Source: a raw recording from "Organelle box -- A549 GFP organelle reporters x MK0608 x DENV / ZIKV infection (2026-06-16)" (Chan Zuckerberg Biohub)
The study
Live A549 human lung adenocarcinoma cells carry one GFP organelle marker and one mCherry virus reporter. Wells combine infection (dengue, Zika or none) with MK-0608, an inhibitor of viral genome replication, or its solvent DMSO.

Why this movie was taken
It is one field of well C3, dengue virus with DMSO; other wells with this marker are uninfected or drug-treated. Fields of a well may overlap and are not independent replicates. Top left: GFP-G3BP1, a stress-granule marker. Top right: label-free phase, one plane. Bottom left: mCherry pAL40, a dengue infection sensor; from general knowledge, not the record, such sensors are anchored in the endoplasmic reticulum and move into the nucleus once cut by the viral protease. Bottom right: merge, GFP green, mCherry magenta. There are only 4 frames, at 0, 6, 12 and 18 h after the first; filming began a few hours after virus was added, dose not given. Cells can move, divide or detach unseen between frames. Scale 0.353 µm per pixel. GFP is a maximum projection that may miss part of the cells' depth. Fluorescence is at gamma 0.7 and bright parts can saturate; bleaching, drift and focus are uncorrected.

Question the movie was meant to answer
Do the distributions of the sensor and G3BP1, and the cells themselves, change over 18 h, and in which cells?

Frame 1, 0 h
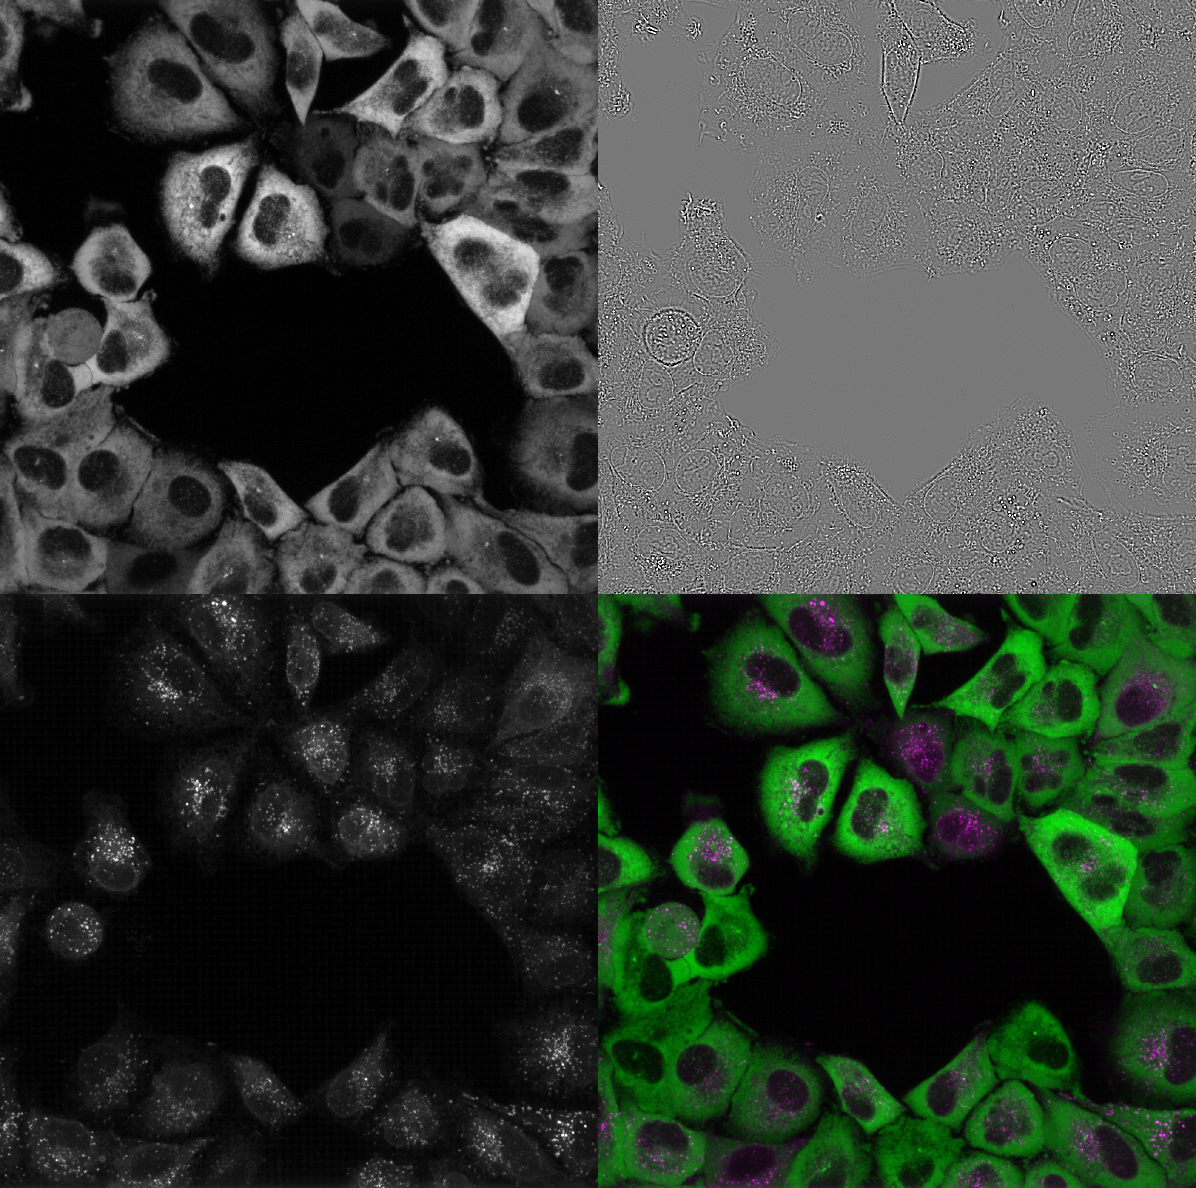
These A549 lung epithelial cells have met dengue virus, with only DMSO, so replication is uninhibited. In dengue infection generally, the incoming RNA is translated at the endoplasmic reticulum (ER), where the viral protease cuts the polyprotein and new RNA is copied. The sensor asks where that protease is active: cut sensor should leave the ER and enter the nucleus. G3BP1 asks about stress: it is normally soluble in cytoplasm and condenses with stalled mRNAs into stress granules, a response flaviviruses often suppress.

Most cells look unstressed and give no clear sign of sensor cleavage. G3BP1 fills the cytoplasm and spares the nuclei, with only sparse small dots in some cells. The sensor forms a faint cytoplasmic haze, rims some nuclei as expected of ER, and gathers in perinuclear puncta, possibly lysosomes holding acid-resistant mCherry. Two adjacent cells with little G3BP1 show sensor haze over the nucleus, which could be overlying ER or early cleavage. Marker levels vary between cells, so each cell is best compared with itself.

The cells form a spread sheet around an open gap. One is rounded, with G3BP1 throughout and no visible nuclear exclusion, so it is probably in mitosis, though detachment is possible. Infection may already be under way, but this frame cannot show in whom.

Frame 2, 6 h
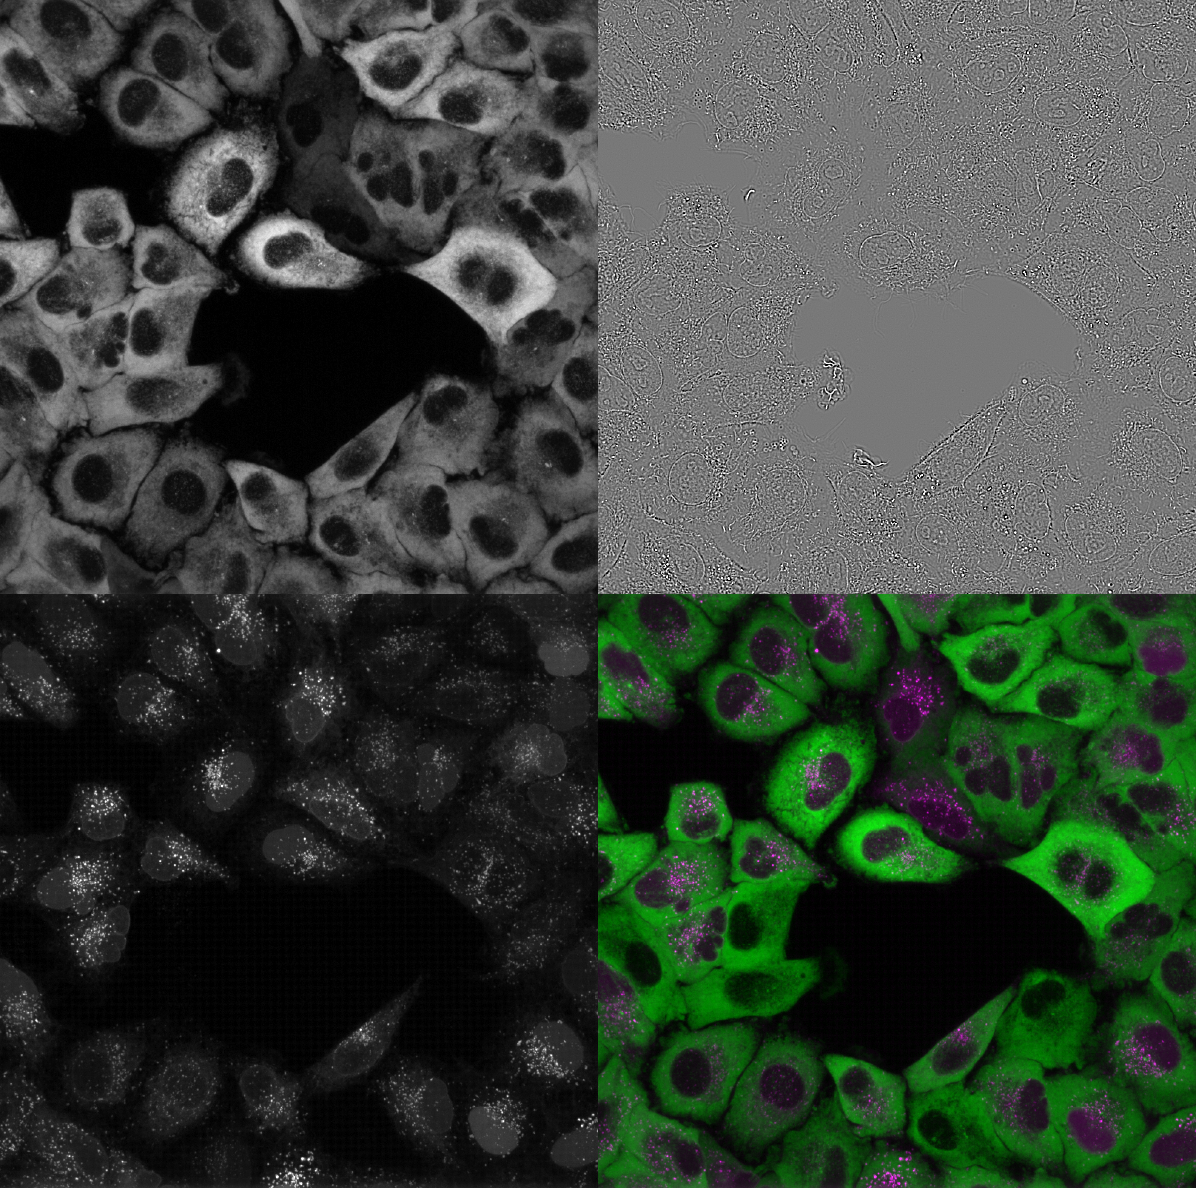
The viral protease is now probably active in a minority of cells. The sensor evenly fills roughly a quarter to a third of nuclei above the surrounding cytoplasm, as expected if dengue proteins made at the ER are cutting it free; another ER-anchored dengue sensor began moving about 8 h after infection (PMC9640912). The brightest filled nuclei lie in the sheet away from the gap. The two neighbouring G3BP1-rich cells beside the gap are easiest to follow: their nuclei held little sensor at 0 h and are now filled, while perinuclear puncta remain. In the upper G3BP1-poor cell, a nucleus-shaped fill now favours cleavage over overlying ER. Elsewhere, including the G3BP1-rich binucleate cell on the far side of the gap, nuclei stay dark. Those cells may be uninfected or at an earlier stage, or make too little sensor to tell.

G3BP1 remains diffuse without obvious stress granules, even where the sensor is nuclear. Flaviviral suppression could explain this, but so could a lack of stress.

The cells have spread and moved, so the cell-free area falls to about half. The rounded cell is gone. Two adjoining cells rich in sensor puncta, one with a lobed nucleus, now lie about where it was, so it may have divided; reattachment or detachment remains possible.

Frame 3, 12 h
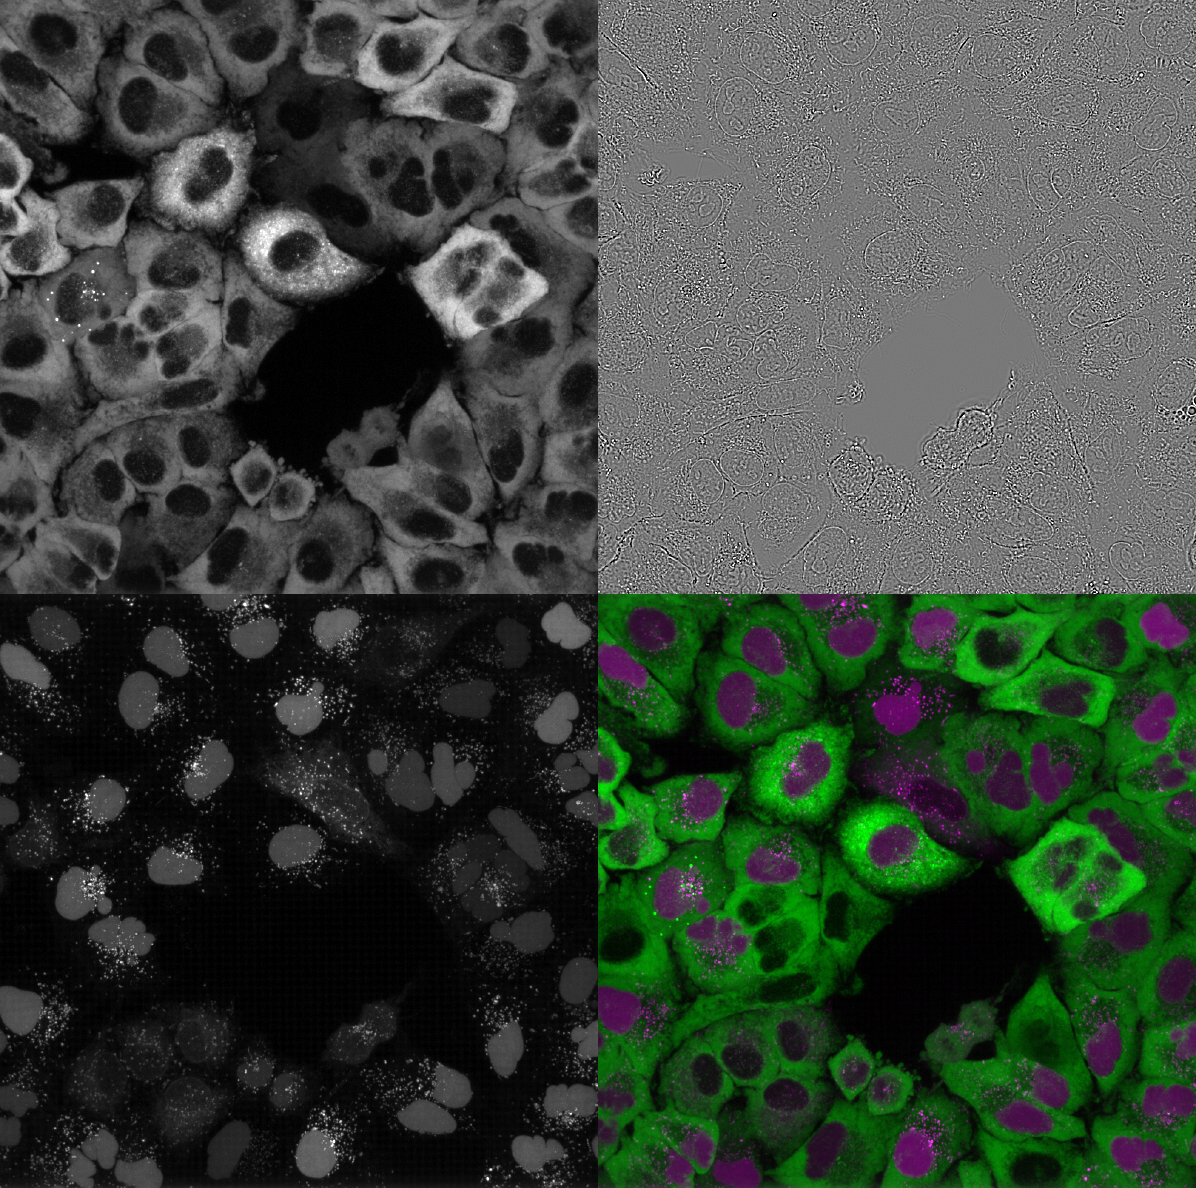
Viral protease activity has probably spread to most cells and built up in those that responded first. The sensor now fills nearly two-thirds of nuclei, more brightly and evenly than at 6 h, with little cytoplasmic haze, which favours relocation over a simple rise in expression. Two adjoining multinucleate cells beside the G3BP1-poor pair now join in; their largest nuclei are unequally bright, so each seems to keep its own timing. Of the G3BP1-poor pair, the upper nucleus is bright while the lower cell still holds its sensor in cytoplasm, so neighbours differ in timing or infection.

One sensor-positive cell, near where the rounded cell had been, has newly condensed G3BP1 into bright dots about 1 µm across. Those in its outer cytoplasm stand apart from sensor puncta and are probably stress granules; some near the nucleus overlap and could be lysosomal. Finer dots appear in the lower G3BP1-rich cell beside the gap. Most sensor-positive cells show none, so nuclear sensor alone does not predict them.

Cells are still dividing. Two small cells on the gap's lower edge at 6 h have been replaced by two pairs of small blebbing cells, probably re-spreading daughters, though dying cells can also bleb. Two neighbours at the lower left that kept their sensor cytoplasmic have become four nuclei that still exclude it. The binucleate cell's place now holds two adjoining parts with several weakly labelled nuclei, also suggesting division. The sheet keeps closing the gap.

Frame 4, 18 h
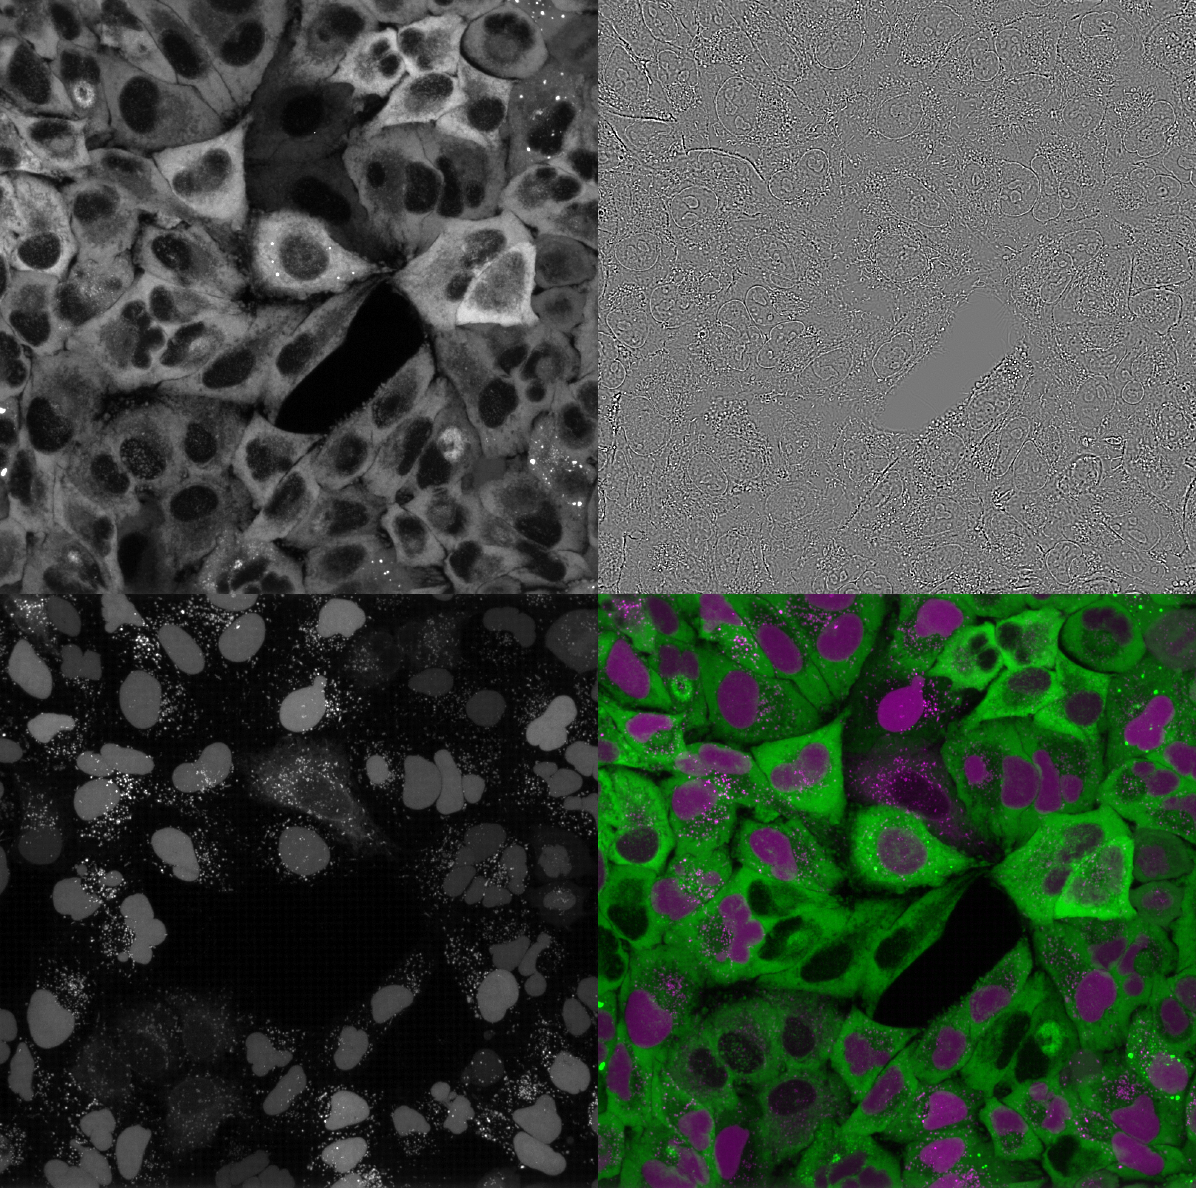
Protease-dependent relocation of the sensor now spreads little further: about two-thirds of nuclei are filled, only slightly more than at 12 h, and most of those already filled brighten modestly. The clearest gain is in the four small cells at the gap's lower edge, whose weakly labelled nuclei are now distinctly filled; the two adjoining multinucleate cells brighten too. The lower G3BP1-poor cell still holds its sensor in cytoplasm, as do the four nuclei's worth of holdouts at the lower left, so these have the reporter but little sign of cleavage and are probably uninfected or delayed.

G3BP1 condensation is the main new change, though still in a minority of cells. The cell that held bright dots at 12 h now has only faint ones, yet about six clusters of round dots near 1 µm across are now present, including coarser ones in the lower G3BP1-rich cell beside the gap. Where the nucleus is clear, these cells are sensor-positive. Most dots lie apart from sensor puncta, which favours stress granules over lysosomes. In A549 cells a different dengue strain triggered the upstream stress signal late, after 12 h and peaking near 24 h (PMC10653888), which would fit. A few cells also gather G3BP1 into a compact patch or ring beside the nucleus.

Four spread, sensor-positive cells now occupy the places of the blebbing pairs, favouring division and re-spreading over death. The sheet is denser and the gap is a slit, so infection has not caused obvious widespread cell loss by 18 h.

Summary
Dengue RNA is translated at the endoplasmic reticulum, where the viral protease should cut the anchored sensor and let it enter the nucleus. At 0 h, A549 cells held most sensor in cytoplasmic haze and perinuclear puncta. By 6 h it filled roughly a quarter to a third of nuclei, mostly weakly; by 12 h nearly two-thirds, brightly, while cytoplasmic haze fell; by 18 h late responders, especially four small cells at the gap's edge, had filled. This progression probably reflects infection and accumulating protease at different times in different cells. Some cells kept cytoplasmic sensor throughout, including the lower G3BP1-poor cell and a group at the lower left.

G3BP1 stayed mostly diffuse and outside nuclei. Bright dots appeared mainly in one cell at 12 h and had faded there by 18 h, when about six clusters were present. Most lie apart from sensor puncta, so stress granules are likely but unconfirmed. Flaviviral suppression or lack of stress could explain their absence elsewhere. Meanwhile cells spread, moved and apparently divided; the cell-free area fell from about 28% to 3% of the field without obvious widespread loss.

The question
Largely answered. The sensor clearly redistributes: comparing 0 h with 6 and 12 h shows nuclei filling in most cells, and 18 h shows late gains. The two G3BP1-rich cells beside the gap and the upper G3BP1-poor cell are easiest to follow; the cytoplasmic holdouts are the counterexample. Cells with almost no sensor are uninformative. G3BP1 condenses only in a minority (12 and 18 h), apparently within sensor-positive cells, but nuclear sensor alone does not predict it. Control fields support a viral cause for the sensor change: two uninfected fields show no such filling through 18 h, a second infected field matches this one, and one infected MK-0608 field fills about 6 h later rather than not at all. G3BP1 clusters at 18 h are several in both infected DMSO fields and none or one in each of the other four fields compared, suggestive with so few fields. The sheet also closes in the uninfected fields, so that needs no infection. Six-hour gaps hide onset, granule lifetime and cell fate.

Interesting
1. Holdouts cluster. At the lower left, two cells that exclude sensor from nuclei at 6 h appear to have become four by 12 h, still excluding it at 18 h. They could be sister cells sharing low permissiveness or strong antiviral signalling, or simply missed by virus. The pattern is clear, the cause a guess. Lineage tracking, then viral RNA and interferon-response staining, would test this.

2. What looks like one large multinucleate cell is probably two neighbours pressed together. They are separate at 0 h, their largest nuclei differ in sensor at 12 h, and a seam is visible between them at 18 h, all against fusion. Each has several nuclear lobes, as do uninfected cells here, so infection need not explain it. A membrane marker would settle it.

3. At 18 h a few cells hold a compact G3BP1-bright patch or ring beside the nucleus. The second infected field has similar patches; uninfected and MK-0608 infected fields show none as clear. Flaviviruses gather ER into perinuclear replication compartments (PMC10754076), and G3BP1 joins Zika replication complexes (PMC6613768), so these could be viral compartments; engulfed debris or overlap is possible, and one patch lies in a cell with almost no sensor. Confidence is low; staining for double-stranded RNA, ER and membrane would test it.

